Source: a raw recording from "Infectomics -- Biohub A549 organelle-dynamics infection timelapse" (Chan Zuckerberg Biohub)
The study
Live A549 human lung adenocarcinoma cells carrying fluorescent reporters are filmed over time on Mantis, a combined label-free and light-sheet microscope. In this experiment wells are listed as uninfected or dengue virus, MOI 5.

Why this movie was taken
It is one of many fields collected to follow organelles during infection; nobody chose it for what it shows, so it may be uneventful. Well D2 is listed as dengue, MOI 5, but that label is doubtful and the well may be an uninfected control. Left: fluorescence, green = SEC61B (endoplasmic reticulum), magenta = pAL40 (viral infection reporter). From general knowledge, not the record, such sensors are anchored in the endoplasmic reticulum and move into the nucleus when cut by the viral protease. Right: label-free phase of the same field, one plane. 67 frames, 30 min apart, 3 to 36 h after infection if the archive's time applies to the first frame; 0.227 µm per pixel. Fluorescence is a projection that may miss part of the cells' depth, shown at gamma 0.7 with fixed contrast; bright parts can saturate. Bleaching, drift and focus are uncorrected.

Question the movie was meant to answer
Do the endoplasmic reticulum, the location of the reporter and the cells' shape or number change over this period, and if so when and in which cells?

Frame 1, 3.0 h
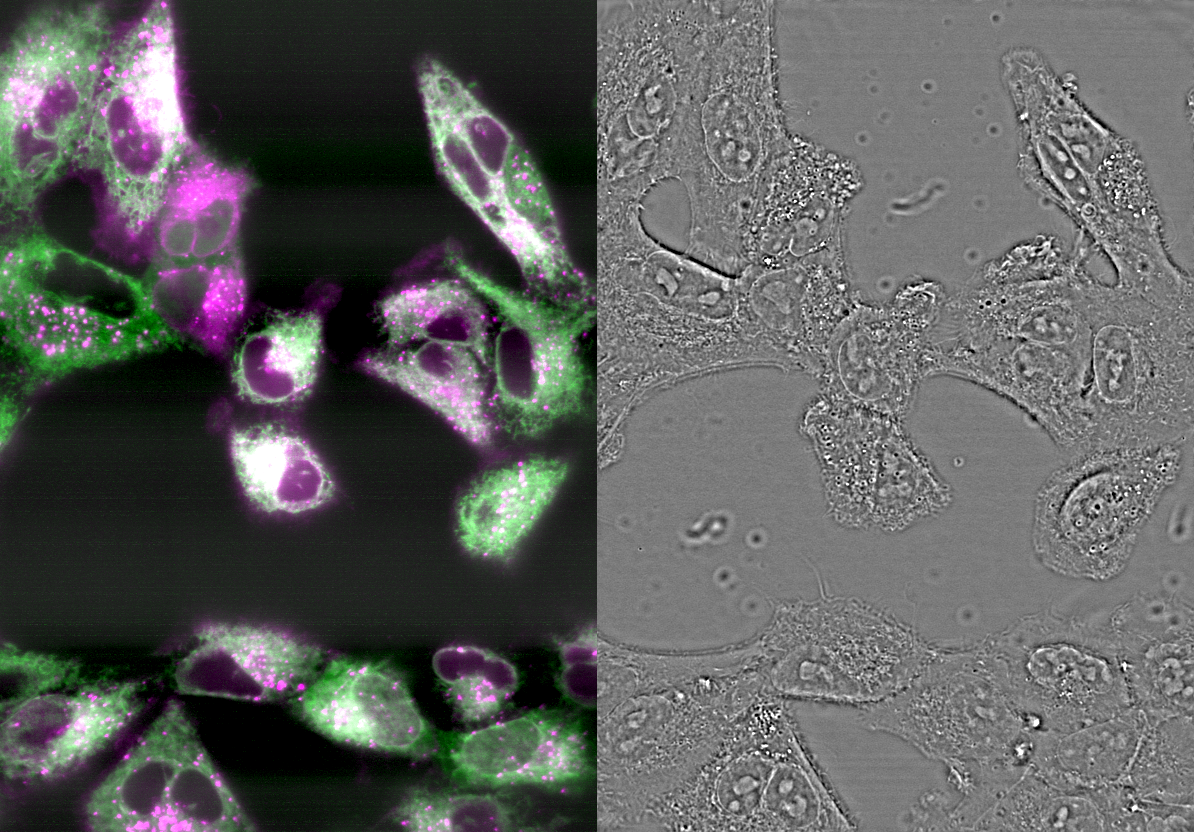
These A549 lung cancer cells form a loose, sub-confluent sheet. Each cell's endoplasmic reticulum (ER) is one continuous membrane system, including the nuclear envelope, where membrane and secreted proteins enter through the Sec61 channel. SEC61B, a channel subunit, marks it here as a lacy peripheral network, dense perinuclear membrane and thin nuclear rims. Dengue virus translates its polyprotein on ER membrane and remodels that membrane into replication sites. Its NS2B-NS3 protease would be expected to cut an ER-anchored reporter and send the freed part into the nucleus, so the experiment can test ER shape, reporter location and cell survival together.

At 3 h the cells look healthy: they are spread and attached, with clear nucleoli in phase, and several appear to hold two nuclei. pAL40 mostly overlaps the ER and also sits in bright puncta, possibly endolysosomes or aggregates. Its level varies widely; two adjoining cells carry much reporter but little SEC61B, probably reflecting uneven transgene expression. Many nuclei hold a weak pAL40 signal, well below the cytoplasm. So early in infection this is better read as baseline, perhaps leak or projection haze, than as cleavage. With the well's infection status doubtful, only a later rise in nuclear signal, cell by cell, would be informative.

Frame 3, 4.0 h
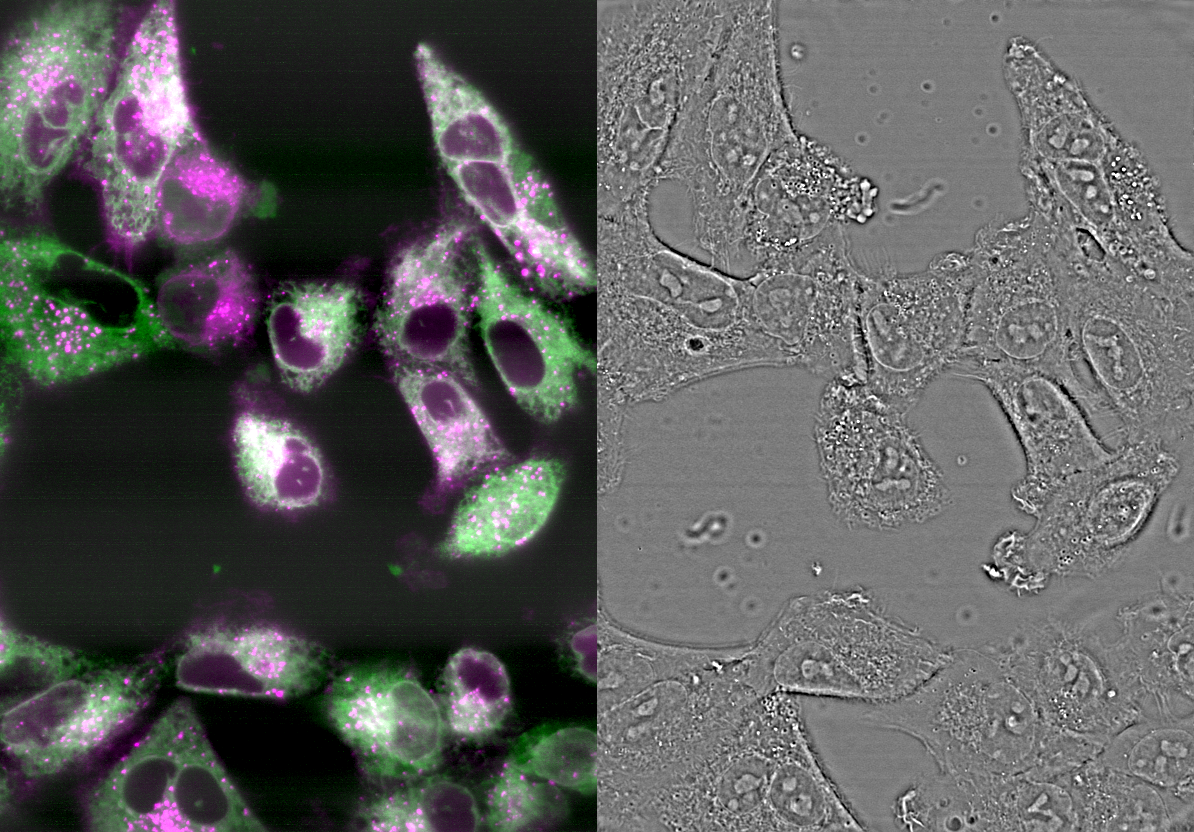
The cells are mainly crawling and remodelling their edges, a normal activity of sub-confluent A549 cells that says nothing specific about infection. In the central pair, whose nuclei lay side by side at 3 h, the upper cell moves toward the spindle-shaped neighbour while the lower one elongates, so their nuclei draw apart. The adjoining cell first stretches a long ER-filled process, then shortens it. Ruffles in phase mark active edges, probably driven by actin. The ER travels with each cell and keeps its lacy edge and intact nuclear rims; thin SEC61B-bright lines inside some nuclei are probably envelope folds.

pAL40 shows no convincing rise in any nucleus, so cleavage is still not evident. Its faint haze reaches beyond the SEC61B network into some ruffled margins, so part of the reporter may lie outside the ER. The two-lobed nucleus of the upper reporter-rich cell now looks single, so it was probably one folded nucleus, not two.

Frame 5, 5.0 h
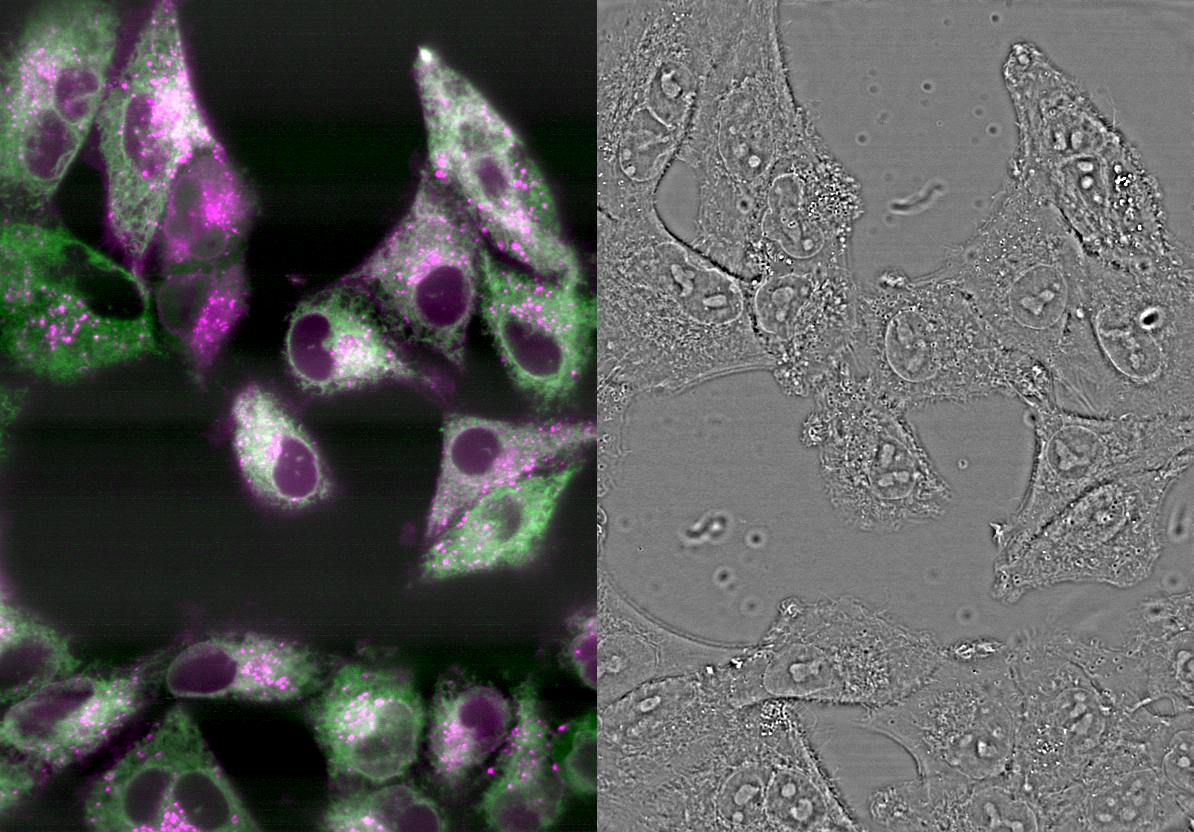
The cells are still exchanging neighbours by crawling. The central pair, which were drawing apart, now separate fully: the lower cell pulls free by 4.5 h and spreads into a triangle against the SEC61B-rich cell below. The upper one fans out toward the cell with the indented nucleus, which stretches a process the opposite way. The ER extends into these new shapes with its lacy edge intact. No cell divides or dies in view.

In the spindle-shaped cell with two nuclei, SEC61B and pAL40 together veil the nuclei, while phase still shows both intact. ER probably lies over them as the cell thickens; cleavage would instead raise pAL40 alone inside the nucleus. Elsewhere nuclear pAL40 stays low and steady. Its puncta gather beside several nuclei, including within the nuclear indentation, where the centrosome often sits, which fits endolysosomes but does not prove it. The upper reporter-rich cell's nucleus looks lobed again, consistent with a flexible, folded nucleus.

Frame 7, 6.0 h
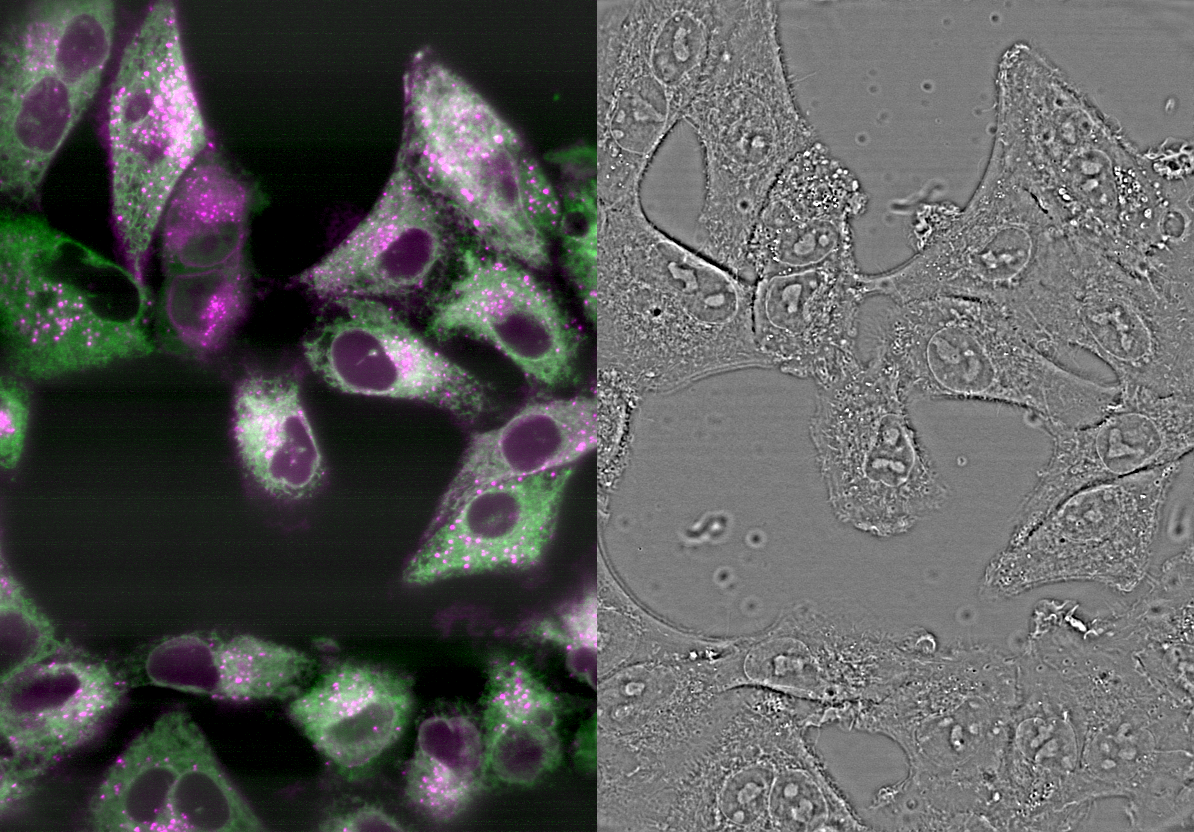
The cells keep migrating while their ER and nuclei deform with them. The upper cell of the former central pair reaches toward the reporter-rich pair: a thin tip makes apparent contact by 5.5 h, then SEC61B-marked ER fills the broadening process as the nucleus follows. Its free edge bows inward toward the spindle-shaped cell, suggesting tension between adhesions. The indented nucleus rounds out while the neighbouring cell's nucleus becomes notched, so these are probably reversible mechanical changes, not damage.

ER now veils much of the nucleus in the tall cell above the reporter-rich pair, yet clears from that of the SEC61B-rich cell beside the triangular one. This two-way change supports the earlier reading that ER shifts over or under nuclei. In the reporter-rich pair, pAL40 traces the nuclear rims with a dimmer interior, as expected for a largely ER-anchored, uncleaved sensor. No nucleus shows a convincing pAL40 rise, and no cell visibly divides or dies.

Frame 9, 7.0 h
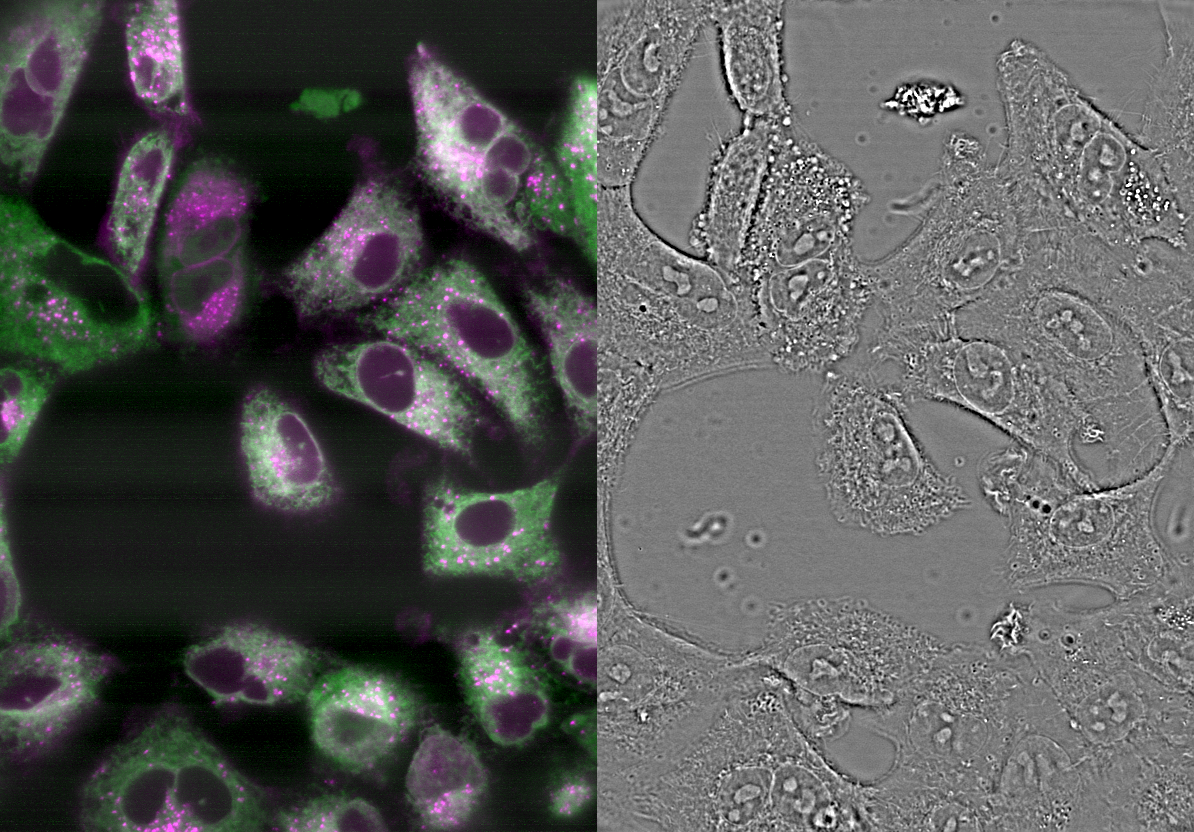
The first clear division is under way: the tall cell beside the reporter-rich pair rounds up by 6.5 h, still tethered by retraction fibres. By 7 h it has become two narrow, re-attached daughters, each with a smaller nucleus and a SEC61B-marked rim, so ER membrane has probably resealed around the separated chromosomes. The ER veil noted over its nucleus at 6 h may therefore reflect thickening before mitosis. The fibres carry pAL40, supporting a reporter pool outside the ER, perhaps at the plasma membrane. Neither daughter nucleus is reporter-bright, although envelope breakdown would let cytosol mix with nuclear contents.

In the spindle-shaped cell, ER clears to reveal dark nuclear profiles, two at 6.5 h and three at 7 h, as expected for ER overlying intact, lobed nuclei. Its neighbour pulls back its long process, then respreads, while the triangular cell leaves the SEC61B-rich one. Cleavage remains unsupported, and one division does not settle infection status.

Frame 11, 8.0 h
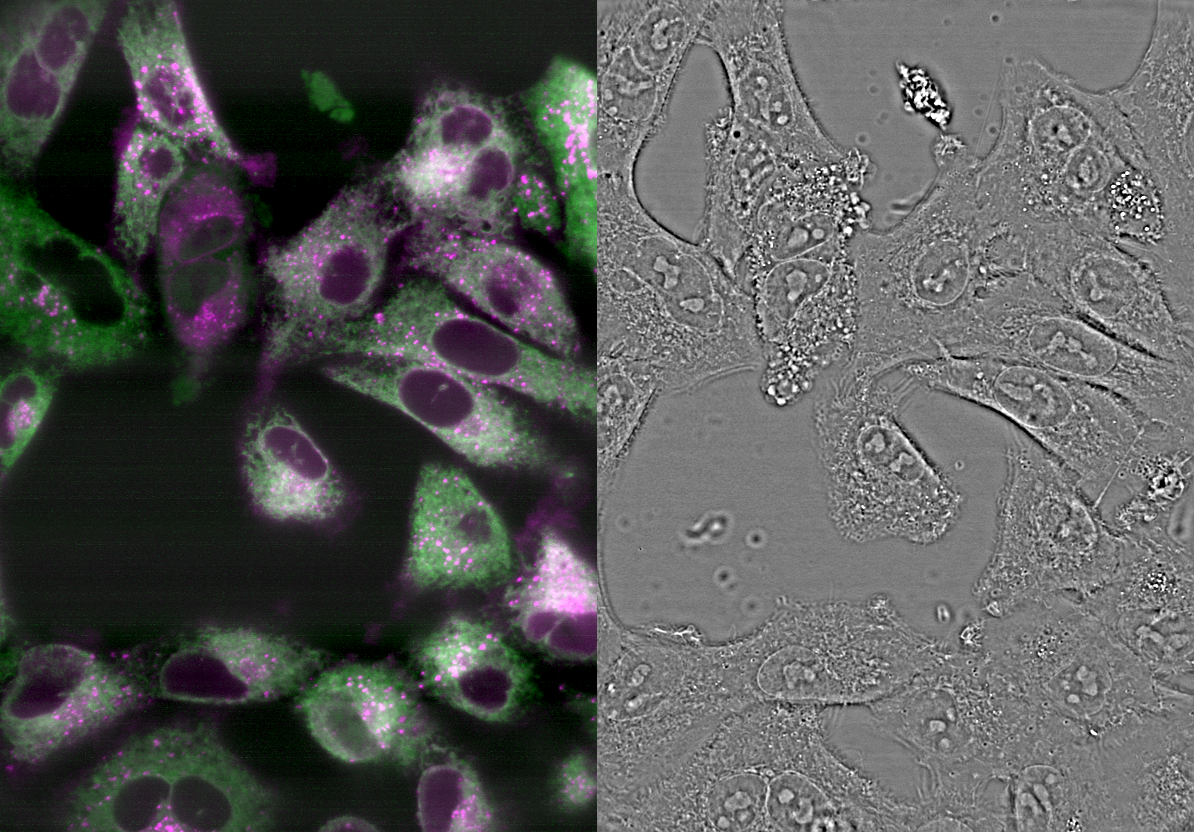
The new daughters spread back into interphase shape. The lower broadens by 7.5 h, and by 8 h both are flat, with nucleoli visible in phase and a SEC61B network around each nucleus, so ER and nuclear organisation recover soon after division. Neither nucleus becomes reporter-bright.

The SEC61B-rich cell contracts from a broad quadrilateral to a compact triangle while ER progressively veils its nucleus, leaving a small dark gap. The nucleus is still discernible in phase, so this reversal of the 6 h clearing fits ER sliding over it as the cell thickens; early mitotic rounding is possible but not shown. The lone cell keeps dense ER on one side of its nucleus, with separate tubules opposite, while a pAL40-marked process from the cell above reaches toward it.

The reporter-rich pair gathers refractile granules or blebs at one end, perhaps stress or local retraction; its nuclei remain intact. No convincing nuclear pAL40 rise supports cleavage.

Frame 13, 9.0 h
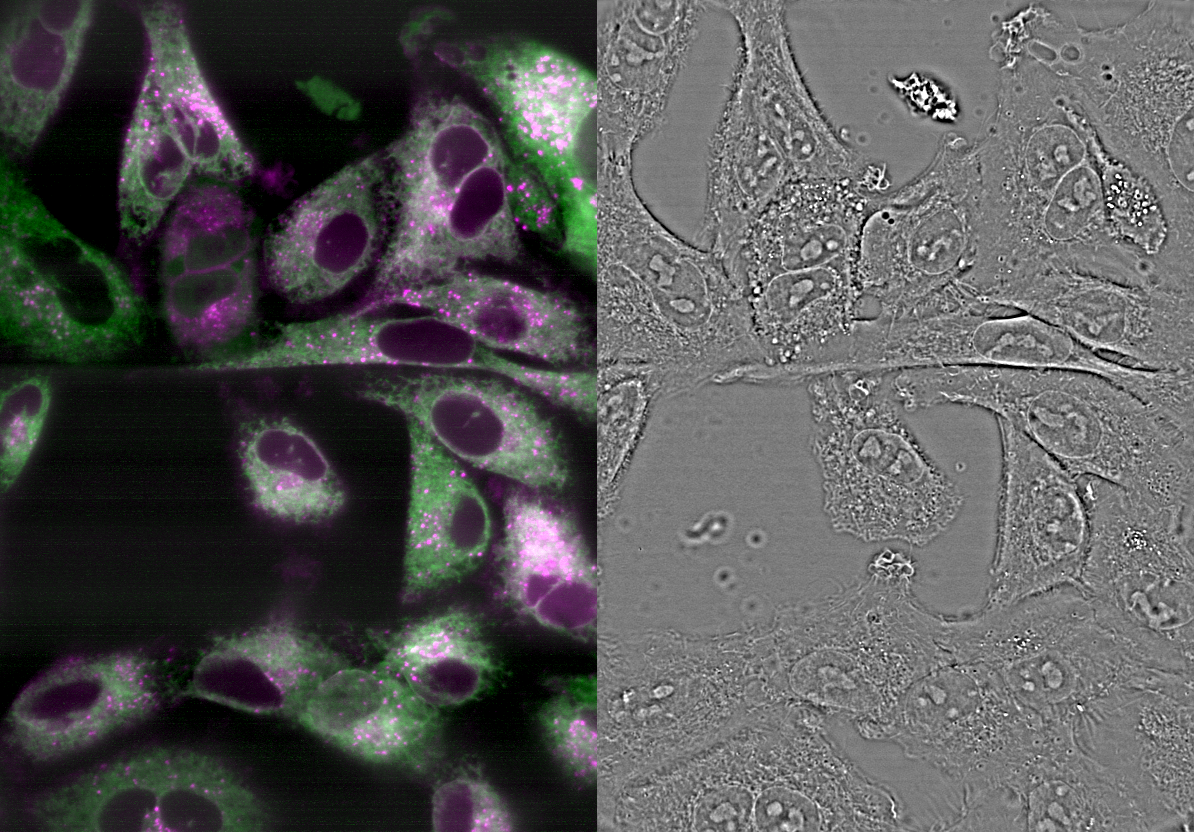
Contractile tension is probably reshaping the central group as cells trade contacts. The SEC61B-marked cell with the large oval nucleus draws out into a long, taut process toward the reporter-rich pair. Its nucleus narrows along the same axis, as expected when the cytoskeleton pulls on it, while its nuclear rim stays smooth. The neighbour below parts from it and its nucleus rounds up. The upper cell of the former central pair withdraws the pAL40-marked process it had extended toward the lone cell and becomes compact.

The SEC61B-rich triangular cell reopens a clear, rimmed nucleus by 8.5 h, so the veil was transient ER overlap, not entry into mitosis. The binucleate cell spreads its dense juxtanuclear ER outward. The recent daughters' nuclei now lie side by side without an obvious boundary; they may overlap, or cytokinesis may have been incomplete. The reporter-rich pair loses its granular tip but stays attached. No nucleus shows a convincing pAL40 rise, so cleavage remains unsupported.

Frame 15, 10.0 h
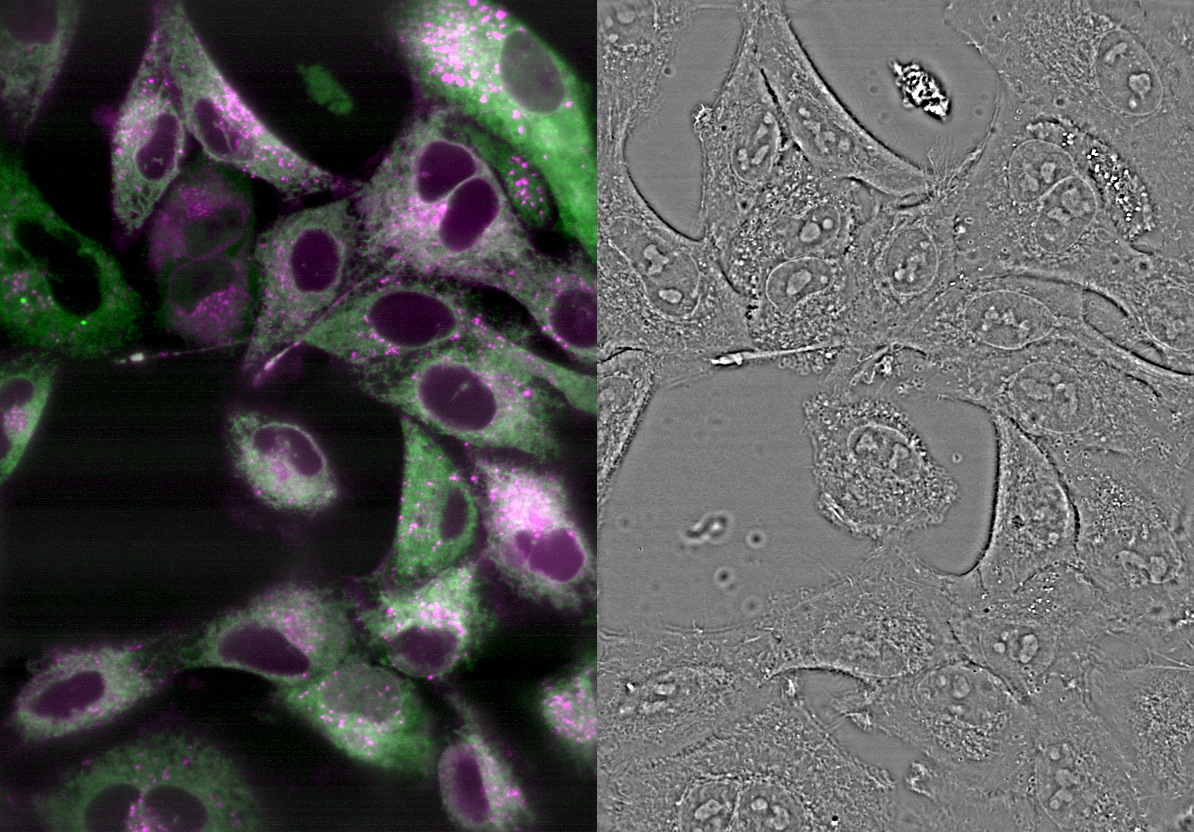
The stretched cell in the central group lets go at one end and recoils, as expected when an adhesion fails under the tension inferred at 9 h. Its long process shortens by 9.5 h, and by 10 h its nucleus has relaxed to a broad oval. A thin strand stays behind near the reporter-rich pair with a bright stub carrying SEC61B and pAL40, so some ER was probably stranded in the retracting tail.

The recent daughters crawl apart: their nuclei separate, a gap opens between their bodies, and one stretches toward the binucleate cell. Their side-by-side nuclei at 9 h were therefore overlap, not failed cytokinesis.

The pAL40-rich cell beside the triangular one has the most reporter-bright nucleus in view. It was already brighter than its neighbours at 9 h, under very strong cytoplasmic signal, so haze or high expression could explain it. It is worth following, but it is not yet evidence of cleavage. Other nuclei stay low, and no cell visibly dies.

